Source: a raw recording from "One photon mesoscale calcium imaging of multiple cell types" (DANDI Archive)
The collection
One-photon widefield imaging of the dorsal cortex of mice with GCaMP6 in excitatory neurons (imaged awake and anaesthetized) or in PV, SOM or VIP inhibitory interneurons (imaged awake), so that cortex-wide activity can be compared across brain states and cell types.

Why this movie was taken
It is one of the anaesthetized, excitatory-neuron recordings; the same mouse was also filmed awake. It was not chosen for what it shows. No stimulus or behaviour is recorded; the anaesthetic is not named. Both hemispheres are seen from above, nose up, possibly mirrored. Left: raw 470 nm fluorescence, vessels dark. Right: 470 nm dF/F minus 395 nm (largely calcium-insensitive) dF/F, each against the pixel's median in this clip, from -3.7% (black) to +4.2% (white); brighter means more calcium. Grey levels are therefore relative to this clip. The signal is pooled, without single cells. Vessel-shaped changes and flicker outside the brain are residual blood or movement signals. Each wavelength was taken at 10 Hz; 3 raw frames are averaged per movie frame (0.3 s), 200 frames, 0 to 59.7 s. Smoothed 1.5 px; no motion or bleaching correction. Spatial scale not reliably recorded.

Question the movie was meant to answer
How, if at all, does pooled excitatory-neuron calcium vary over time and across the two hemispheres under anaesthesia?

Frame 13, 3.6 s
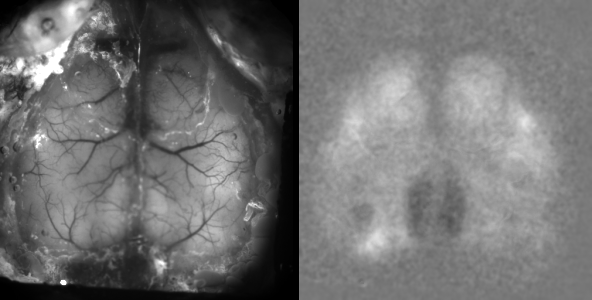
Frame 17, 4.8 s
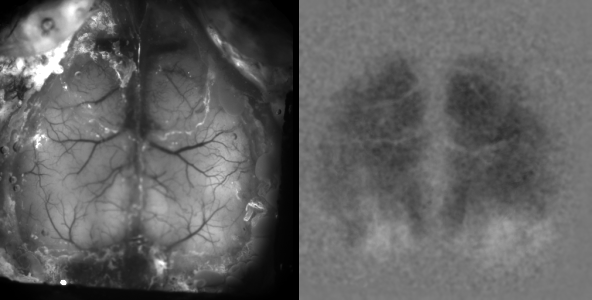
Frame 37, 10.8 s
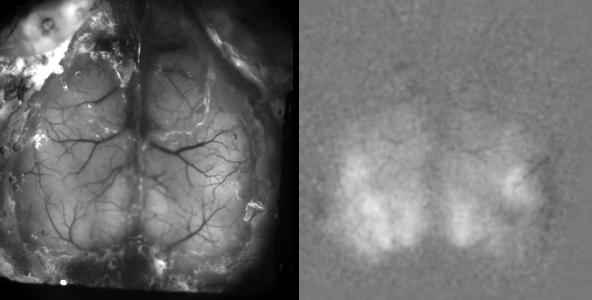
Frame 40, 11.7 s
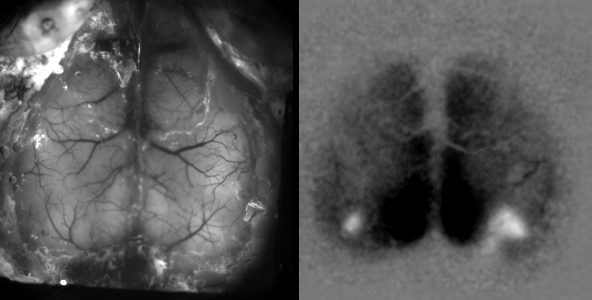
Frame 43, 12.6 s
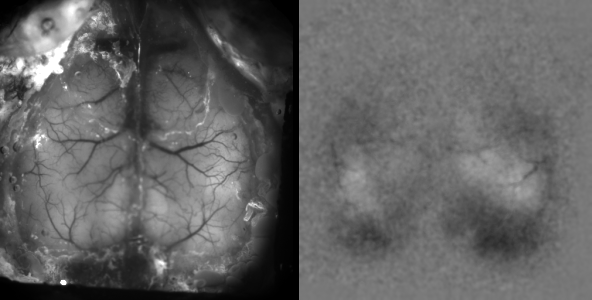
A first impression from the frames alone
Retrosplenial-like and visual-like cortex often take opposite states, in both directions. Seen: visual-like foci are raised while the strips are low at 3.3, 6.6, 11.7, 13.5 and 35.1 s. The strips are raised while visual-like territory is low, in one or both hemispheres, at 21.9, 27.0, 33.9, 45.9, 49.2 and 56.1 s. The visual-like low at 49.2 s had no visible preceding burst. Both are raised at 37.5 s and both low at 1.5 s, so opposition is not fixed. Inference: a competitive state (recruited inhibition or switched thalamic drive) may sit on top of a shared global signal, which could explain why average coupling is weakly positive although single moments are opposed.

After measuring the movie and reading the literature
Midline and visual cortex seldom take opposite states
In an anaesthetized mouse, two rear cortical regions sometimes show opposite calcium levels, but clearly so in only 21 of 200 frames, about half what two unrelated signals would give, so these striking frames are no evidence of competition, although rare competition cannot be excluded.

First, what counts against the claim and what could not be tested. The first reader proposed that midline strips placed like retrosplenial cortex and a posterolateral patch placed like visual cortex often take opposite calcium states, perhaps through competition. Clear opposition occurs in 21 of 200 frames, about half the 40 expected if the two signals were unrelated, and in 0 of 6 movies does it exceed that level. Cause could not be tested: there is no electrophysiology, no SOM or VIP movie was offered, and the anaesthetic is unnamed.

The frames themselves are real. Of 11 cited moments, 10 are opposite in sign in both hemispheres, but only four pass half a standard deviation in both regions. The clearest, at 49.2 s, has strips at +3.2% and visual-like patches at -1.5 and -1.8%, against background within 0.15%. Raw 470 nm fluorescence shows it too.

Over the clip the regions rise and fall together, r = +0.42 at zero lag. Linear coupling alone predicts about 18 opposed frames, so 21 needs no switching. A mixture model prefers one state and 16 of 18 opposed episodes last a single 0.3 s frame. Choice of box, pixel or coarser averaging does not change this.

Competition might hide beneath a shared global signal. Removing the whole-cortex mean produces a negative correlation (-0.15), but a reference that leaves out the two regions gives +0.11, and one from front cortex +0.29. The negative sign is thus forced by the method, and other cortical pairs at the same distance show it equally.

Some measurements go the other way. One residual test gives 41 opposed frames against 33 (P = 0.03, uncorrected, of 18). The pair is more loosely coupled here than 91% of distance-matched pairs. Strips drift upward relative to visual cortex (P = 0.016), so early opposed frames tend to be visual-up and later ones strips-up. And the linear-coupling test detects opposition planted in 10% of frames only a third of the time. Frequent opposition is excluded; rare or weak competition is not.

Five other movies show positive coupling throughout: stronger in two anaesthetized mice and the PV mouse, similar in this mouse awake and one other awake mouse.

No associated paper was found. The nearest opened work, PMC10764905, already describes retrosplenial and visual cortex as separate, little-overlapping calcium networks in lightly anaesthetized mice. Inference: two loosely coupled networks will sometimes point opposite ways. I judge this ordinary, with about 0.8 confidence.

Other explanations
1. Competitive or switched states on top of a global signal (about 0.1). For: clean bilateral frames such as 49.2 s; one residual test at P = 0.03 uncorrected. Against: 21 of 200 opposed vs 39.8 by chance, no multi-state fit, 16 of 18 episodes one frame long, residual r positive.
2. Opposition forced by global-signal removal: explains the negative residual. Whole-cortex regression gives r = -0.15 and 49 vs 38.2 (P = 0.02 by shift; 0.26 covariance-matched); leaving both regions out of the reference gives +0.11 and 41 vs 44.7. In a similar test the strip-visual partial r of -0.17 is typical of distance-matched pairs (median -0.20; 54% lower).
3. Slow drift: strip-minus-visual z rises through the clip (r = 0.37, P = 0.016), contributing to the 'both directions'. It depends partly on the 395 nm subtraction: raw 470 nm strips average about -1% in the last 20 s. High-passing does not change the count result.
4. Blood, motion or display clipping as the source of the frames: unlikely. Raw 470 nm is opposed at 3.3, 6.6 and 49.2 s, patches are not vessel-shaped.
5. Lag or travelling wave: cross-correlation nowhere below -0.11 within 2.4 s.

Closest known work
Nearest: PMC10764905 (opened at passages). Wide-field Ca2+ of excitatory neurons with fMRI in lightly anaesthetized mice, with an awake subset. Retrosplenial (OC-7) and visual (OC-2) areas are separate networks, among the least overlapping. Same: two separable regional signals. Differs: many mice, network membership, no frame-by-frame opposition in the passages read. Left as new: only the count that opposition is below the independent-signal level in these clips, which is a minor null result.
PMC11116703 (opened at passages): group ICA of wide-field calcium under graded anaesthesia; retrosplenial components most represented in deep anaesthesia, with coactivation predominant. Differs: retrosplenial-visual opposition not tested in the passages read.
PMC7869084 (opened at passages): quasiperiodic anticorrelated fMRI patterns in lightly anaesthetized mice. Differs: BOLD, slower, other networks.
PMC4923135 (abstract only): global-signal regression may introduce spurious negative correlations.
PMC5328594 (abstract only): spontaneous motifs in GCaMP mice.
PMC3928052 (title in a reference list; could not be opened): activity alternating between motifs.

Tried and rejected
No excess over independent signals in: each hemisphere alone (left 25 vs 39.2, right 17 vs 40.3), pixel-scale foci, box jitter, high-passing, coarser bins, or residuals from references that leave out both regions. No negative lag; no multi-state fit.
Results that went the other way: whole-cortex regression, 49 vs 38.2 (P = 0.02); residual opposition vs covariance-matched, 41 vs 33.0 (P = 0.03 of 18 tests); slow drift (P = 0.016); this clip's raw strip-visual r (0.42) is lower than 91% of distance-matched pairs (median 0.58), so the pair is unusually loose here; at zero threshold, two other movies exceed the covariance-matched count (SLC02 60 vs 44.8, P = 0.01; PV 32 vs 18.8, P = 0.02) but not at 0.5 SD.
Positive controls: planting opposed values in 10%, 20%, 30% of frames gives about 31, 42, 52 counted frames, so the circular-shift test would miss rare opposition.
Projection, averaging, excerpting: 0.3 s averaging could blur faster alternation, which is untested, while coarser averaging keeps the result. The grey level is relative to the clip median, so signs are relative and another excerpt could shift them. The signal pools depth and cells.

